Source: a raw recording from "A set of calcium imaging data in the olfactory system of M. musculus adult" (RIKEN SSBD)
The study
The authors use in vivo two-photon GCaMP imaging in adult mice to compare activity during nasal airflow and during odors at several dilutions, in sensory neuron cell bodies, their axon terminals in glomeruli, and mitral/tufted cells.

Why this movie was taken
It is one trial of many, in a series that includes odor trials (e.g. benzaldehyde 1:2000) and this airflow trial. It films olfactory bulb glomeruli; the labelled structures are inferred to be mitral/tufted cell dendrites. GCaMP (variant not recorded) brightens when calcium rises. Artificial sniffing is inferred, one cycle per 0.6 s. The stimulus is an increase in nasal airflow, rates unknown; its time was not recorded, and onset near 43 s is only inferred from sampled trials of the series. Both panels show the same 477 x 24 µm strip. Top: fluorescence in gray. Bottom: dF/F against the mean of 36-41 s (black no change, red +30%, yellow +80%, white +150% or more, blue -25%, cyan -50%), blurred by 4 µm. 268 frames, 0.104 s apart, each the mean of 3 scans, cover 36.0-63.8 s of a 70 s recording. There is no motion or bleaching correction, and the trial may be uneventful.

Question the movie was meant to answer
Does calcium signal in this strip change when nasal airflow is increased, and if so where, when and in which direction?

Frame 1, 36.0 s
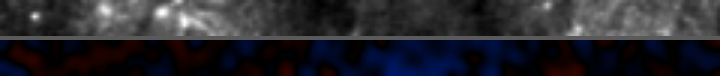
The strip cuts across the glomerular layer of the olfactory bulb, where sensory axons expressing the same odorant receptor converge and release glutamate onto the apical tufts of mitral and tufted cells. Depolarised tufts admit calcium, and GCaMP reports it with a lag. Two textured, brighter territories are probably dendritic tufts of separate glomeruli, flanking a dimmer stretch that may be sparsely labelled or interglomerular tissue. The few compact bright spots could be thick dendrites or small somata; resting brightness reflects indicator amount as well as calcium.

Air alone can drive this circuit: other work shows that many olfactory sensory neurons respond to mechanical force, and sniffing paces bulb activity. Periglomerular and short axon cells inhibit tufts and sensory terminals, so stronger airflow could raise calcium in some glomeruli and lower it in others. The trial tests which of these occurs here.

For now the dendrites appear to be at rest. Departures from baseline are weak, patchy and of both signs, as expected from a frame inside the reference window. The broadest shallow dip lies in the dim stretch between the bright territories; it may be a low point in ongoing, perhaps sniff-paced activity, but noise or slight focus drift over dim tissue could produce it too.

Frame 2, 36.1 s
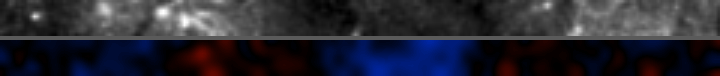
The dim stretch between the two bright territories now looks more like a functional unit than empty neuropil. Its shallow dip deepens within a tenth of a second to about 10% below the baseline mean, and about 14% at its deepest, and fills a coherent block roughly 80 µm wide with fairly abrupt sides. One patch among the bright fibres turns weakly positive, while weak patches elsewhere mostly shift or change sign, as noise would. A mouse glomerulus has a median diameter near 78 µm [PMC12686850], so this could be the dimly labelled tuft of one glomerulus whose dendrites share sensory input, weakening the interglomerular reading.

Because the reference is an average over this period, a dip implies the same tissue is brighter at other moments before 41 s. Calcium may be falling between inhalation-driven bursts, as pumps clear it and GCaMP releases it. Periglomerular inhibition or slight movement of dim tissue remains possible. A rebound recurring every 0.6 s would favour sniff pacing.

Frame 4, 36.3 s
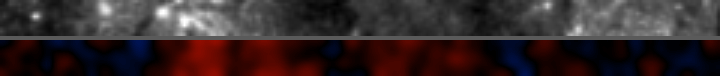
Calcium now appears to be rising in two neighbouring dendritic territories, probably as a fresh burst of sensory input reaches their tufts. The dim block recovers from its trough to near baseline within a tenth of a second, then goes about 6% above it. That speed suits synaptically driven calcium entry reported by a fast GCaMP. The tuft beside it, with the bright fibres, stands about 10% above baseline on average, and up to 17% among the fibres, over about 100 µm including its dimmer flank. The patch that turned positive there at 36.1 s was probably the start of this rise.

The fibre-rich tuft leads the dim block by about 0.1 s, and a narrow quiet gap separates them. Two glomeruli with different sniff phases would do this, but so would an irregular burst in one beside a paced rise in the other. The far bright tuft stays near baseline, which argues against a whole-field focus shift, though local movement could still contribute. This swing precedes the inferred airflow increase, so it is probably ongoing activity; one rebound cannot yet establish a 0.6 s rhythm.

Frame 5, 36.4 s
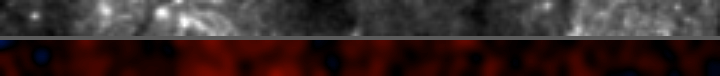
The fibre-rich tuft is just past its peak, as if its burst of sensory input has ended and calcium is being cleared. Its signal slips from about 10% to 7-8% above baseline, most clearly among the bright fibres, while its dimmer flank holds near 8%. The neighbouring dim block also subsides slightly, from about 6% to 5%, instead of building into a larger response, so the lead I gave the fibre-rich tuft remains tentative.

A loss of about a quarter in a tenth of a second needs no special explanation: GCaMP6f, for example, decays over about 150 ms in cortical neurons [PMC7378796], so clearance and calcium unbinding suffice if a similar variant is used here. Meanwhile, the negative patches largely disappear and both outer territories, including the far bright tuft, drift 3-4% positive. A shared inhalation-driven input could do this, but so could a small focus change, which weakens my earlier argument from that tuft's steadiness. This is still pre-stimulus variation.

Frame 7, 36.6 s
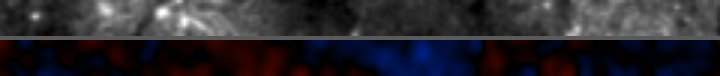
The dim block's dendrites are losing calcium signal again, probably because an input burst has ended and pumps are clearing what entered. From about 5% above baseline at 36.4 s, the block passes through patchy, weak negatives to a coherent dip averaging about 6%, and 10% locally, 0.2 s later. From its peak the fall takes about 0.3 s, against 0.2 s for the larger recovery before it, and a fast rise with a slower decline suits synaptic calcium entry followed by clearance and GCaMP unbinding.

The second trough comes about 0.5 s after the first and may still be deepening, so it is compatible with the inferred 0.6 s sniff cycle, although two troughs do not establish a rhythm. The same abrupt far edge returns, supporting one glomerular unit, though the weaker dip also reaches into the dark gap beside the fibre-rich tuft. That tuft stays weakly positive and the far bright tuft becomes mixed, which argues against a uniform focus shift. Cyclic local movement or inhibition remains possible.

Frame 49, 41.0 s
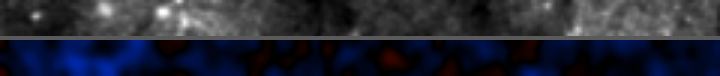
The dendritic tufts keep cycling with no sustained shift as the reference window closes, so their resting activity looks unchanged. Since 36.6 s the dim block has risen and fallen about every 0.6 s, between roughly 8% below and 8% above baseline, as expected if each artificial sniff brings sensory input and clearance or inhibition follows. The outer tissue with the compact spots keeps the same beat about 0.1 s later, and both bright edges of that order persist from cycle to cycle. In the last full cycle the dim block peaks near 10%; it is back at baseline by 41.0 s, when the outer tissue is still about 9% low. The contrast stops near a dark cleft beside the fibre-rich tuft, so these may be separate glomeruli.

The fibre-rich tuft behaves differently. It scarcely follows the sniff cycle, but brightens by about 8% for half a second near 38.4 s, then sags about 5% below baseline. Its lead at 36.2 s was therefore probably another irregular burst rather than a fixed sniff phase. The far bright tuft cycles weakly, by 2-3%. Differing phases and one unpaced tuft favour local input timing, although respiration-locked movement could also be non-uniform.

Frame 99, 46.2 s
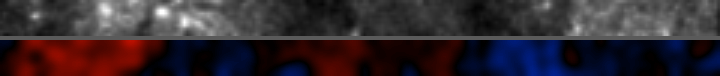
Two dendritic territories have been abruptly excited since 41.0 s, as expected if stronger airflow drives their sensory axons. At about 43.4 s the dim block leaps from a normal trough to about 32% above baseline in 0.3 s, three times its earlier peaks. The outer tissue with the compact spots follows 0.1-0.2 s later and reaches 28-30%. Both keep cycling every 0.6 s, now on a raised level. The dark gap beside the dim block rises by up to 17%, the far bright tuft peaks near 10% for about two seconds, and the fibre-rich tuft gains little. Mechanically sensitive axons could supply the extra input, since airflow paces the bulb partly through mechanosensation [PMC7378796]; residual odour in the stream is another possibility.

The drive is already fading at 46.2 s. The cycle average has fallen from about 24% to 9% in the dim block and from 22% to 13% in the outer tissue, as adaptation or inhibition would produce.

A strip about 50 µm wide between the dim block and the far bright tuft does the reverse. After a blip of 4% it sinks gradually to 5-9% below baseline. Periglomerular or short axon cells could inhibit it, but elsewhere calcium suppression in these dendrites usually accompanies reduced glutamate input [PMC8059884], so its axons may simply be less active. The timing fits the inferred onset but cannot prove it.

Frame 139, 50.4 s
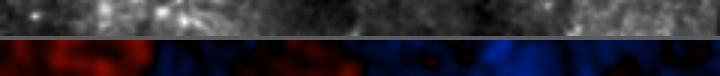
The extra calcium drive to the dendrites has largely faded, while their cycle-by-cycle activity persists. Since 46.2 s the cycle average has dropped from about 13% to 3% in the outer tissue with the compact spots and from 9% to about 4% in the dim block. Both now dip below baseline between peaks of about 12%. The tonic part is lost while the paced swing stays as large as before the step. Receptor adaptation, synaptic depression or inhibition of sensory terminals could do this, but so could an end to the airflow increase.

The dim block rises within 0.1-0.2 s and is already falling when the outer tissue peaks about 0.1 s later. This preserved order supports separate glomeruli with different sniff phases. The fibre-rich tuft fires one burst near 49.4 s, averaging 13% and reaching 25% among its fibres for about 0.4 s. It resembles the burst at 38.4 s, so it is probably irregular ongoing activity rather than a response to airflow.

The strip beyond the dim block stays low, with a cycle average near 10% below baseline at 48 s, but still follows the sniff cycle and briefly passes baseline at 49.6 s, so its suppression is not absolute. The far bright tuft sits about 3% low on average, leaving shared inhibition or focus change possible.

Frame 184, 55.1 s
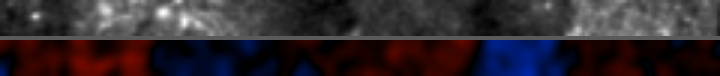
The dendrites' net excitation has gone, leaving their paced activity around the resting level. The dim block swings from about 10% below baseline to 11% above in roughly 0.3 s. The outer tissue with the compact spots dips by about 5%, then climbs to 8% above baseline as the dim block subsides. The preserved lag of about 0.1 s suggests that the drive weakened without retiming the inputs. The end of the airflow increase, or adaptation to it, would both fit.

The strip beyond the dim block does not recover with them: it stays roughly 1-12% low throughout, averaging about 8%. Its level has held nearly steady since 47 s, whereas bleaching or slow focus drift should keep deepening it, so a lasting loss of input or persistent inhibition is likelier.

The fibre-rich tuft has fired two more bursts, near 51.5 and 52.1 s, of about 6-9%, before settling 3-4% low; these also ignore the sniff cycle. The far bright tuft, about 3% low until 53.5 s, has returned to the resting level with peaks near 5% since 53.8 s. The tufts therefore change at different times, and any signal loss is not uniform.

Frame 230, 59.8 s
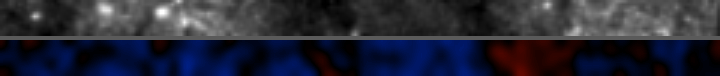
The dendrites have reversed the earlier pattern: the two previously excited territories now sit below baseline, while the strip beyond the dim block has gained calcium signal. The dim block's last normal peak comes at 55.5 s; from the next cycle its peaks no longer reach baseline, and by 57 s it averages about 9% low, swinging from 16% to 4% below. The outer tissue with the compact spots makes one more normal peak at 55.7 s, then sinks to about 8% low by 57 s. Both still cycle, with the outer tissue lagging by 0.1-0.2 s, so the paced input persists at lower effectiveness.

The abrupt start suggests that the airflow increase ended near 55.6 s, leaving adapted receptors, depressed synapses or lingering inhibition behind this undershoot; the offset time is unrecorded. The strip recovers more slowly. It passes baseline at about 57.4 s, peaks near 16% at 58.6 s, and now runs from baseline to about 9% up, so it may be released from inhibition or regain sensory input over two to three seconds.

The far bright tuft dips to about 10% low at 56.5 s and rebounds to 7% up at 59.2 s before falling back, so not all tufts stay depressed. The territories change at different times and in different directions, which a single focus shift would not readily produce.

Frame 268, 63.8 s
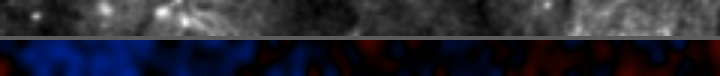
The dim block's dendrites have partly recovered from their undershoot. Their peaks regain baseline from about 61 s and now reach 5% above it, while their troughs still reach 10-12% below, so the cycle average has risen from about 9% to 3% low. Calcium climbs in about 0.2 s and declines over 0.3-0.4 s, as expected of brief synaptic input followed by slower clearance. The far bright tuft also cycles weakly, slightly below baseline.

The outer tissue with the compact spots has not recovered: it stays low throughout the cycle, from about 3% to 10% down, nearest baseline about 0.2 s after the dim block peaks. Having risen and fallen together, these territories now part ways, which suggests locally differing adaptation or inhibition and weakens my 59.8 s reading of a shared aftereffect. The fibre-rich tuft also sits about 3-6% low, so slow bleaching or focus drift could contribute there and in the outer tissue.

The strip peaks again at about 13% at 60.6 and 61.1 s, then subsides by 61.6 s to small phasic peaks of 5-7%, so its rebound was transient. Overall, stronger airflow probably produced modest, mixed-sign, local changes on top of the rhythm; one trial with unknown stimulus timing cannot establish cause.

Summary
Olfactory sensory axons excite mitral/tufted tufts within glomeruli, while local interneurons restrain both; GCaMP reports the resulting calcium. From 36.0 s the dim block, probably one glomerulus, cycled every 0.60 s between about 8% below and above baseline, fitting the inferred sniff pacing. The outer tissue with compact spots followed about 0.1 s later. The fibre-rich tuft barely cycled but fired irregular bursts before and after the inferred onset.

At about 43.4 s the dim block jumped within 0.3 s to about 32% above baseline, and the outer tissue followed within 0.2 s to 28-30%. Dim-block troughs stayed raised for about two seconds; the cycle average fell from 24% to about 4% by 48 s while cycling continued. The strip beyond the dim block sank gradually from about 44 s to 7-10% low and stayed there until about 55 s.

After 55.5 s the dim block dropped within one cycle to about 9% low, and the outer tissue followed to about 8% low. The strip rose above baseline from 57.4 s, peaking at 16% at 58.6 s. By 63.8 s the dim block had partly recovered, the strip was near baseline, and the outer tissue remained low.

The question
Yes, in this trial, though cause is not established. Calcium changes close to the inferred onset, locally and in both directions. The dim block and outer tissue rise at 43.4-43.8 s, far beyond preceding cycles; the far bright tuft gains up to 10% for about two seconds; the strip falls slowly; the fibre-rich tuft changes little. After 55.5 s the first two fall below baseline and the strip later rises. A benzaldehyde trial of the same strip changes at 43.4 s and again near 55.2 s, supporting a stimulus of about 12 s. There the strip and fibre-rich tuft are strongly excited and the outer tissue is suppressed, within nearly the same borders, so these are probably separate glomeruli. In-plane movement is under about 0.3 µm and cannot explain the large steps; focus change could still contribute to weak decreases. Stimulus times are unrecorded and this is one trial.

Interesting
1. The dim block loses most of its sustained excitation within about 4 s, but its sniff-paced swing stays at least as large as before. Receptor adaptation or presynaptic inhibition could remove tonic drive and spare phasic input. I am confident of the pattern, not the mechanism. Imaging sensory terminals while blocking GABA-B receptors would help separate them.

2. The abrupt drop after 55.5 s, lasting about six seconds in the dim block and longer in the outer tissue, could be an off-response from adapted receptors, depressed synapses or lingering inhibition. Its sharp start argues against slow drift or bleaching, and a similar dim-block drop ends the benzaldehyde trial. I am moderately confident. Varying airflow duration with logged valve times should move the drop if it marks offset.

3. The strip runs opposite to the dim block, but slowly: it takes about four seconds to sink and rises about two seconds after the dim block drops. Lateral inhibition could do this, but suppressed mitral/tufted calcium usually accompanies reduced glutamate input [PMC8059884], so airflow may lower this glomerulus's own sensory drive. Confidence in the direction is moderate, in the mechanism low. Imaging glutamate release and calcium together in the strip, over repeated trials, would test it.

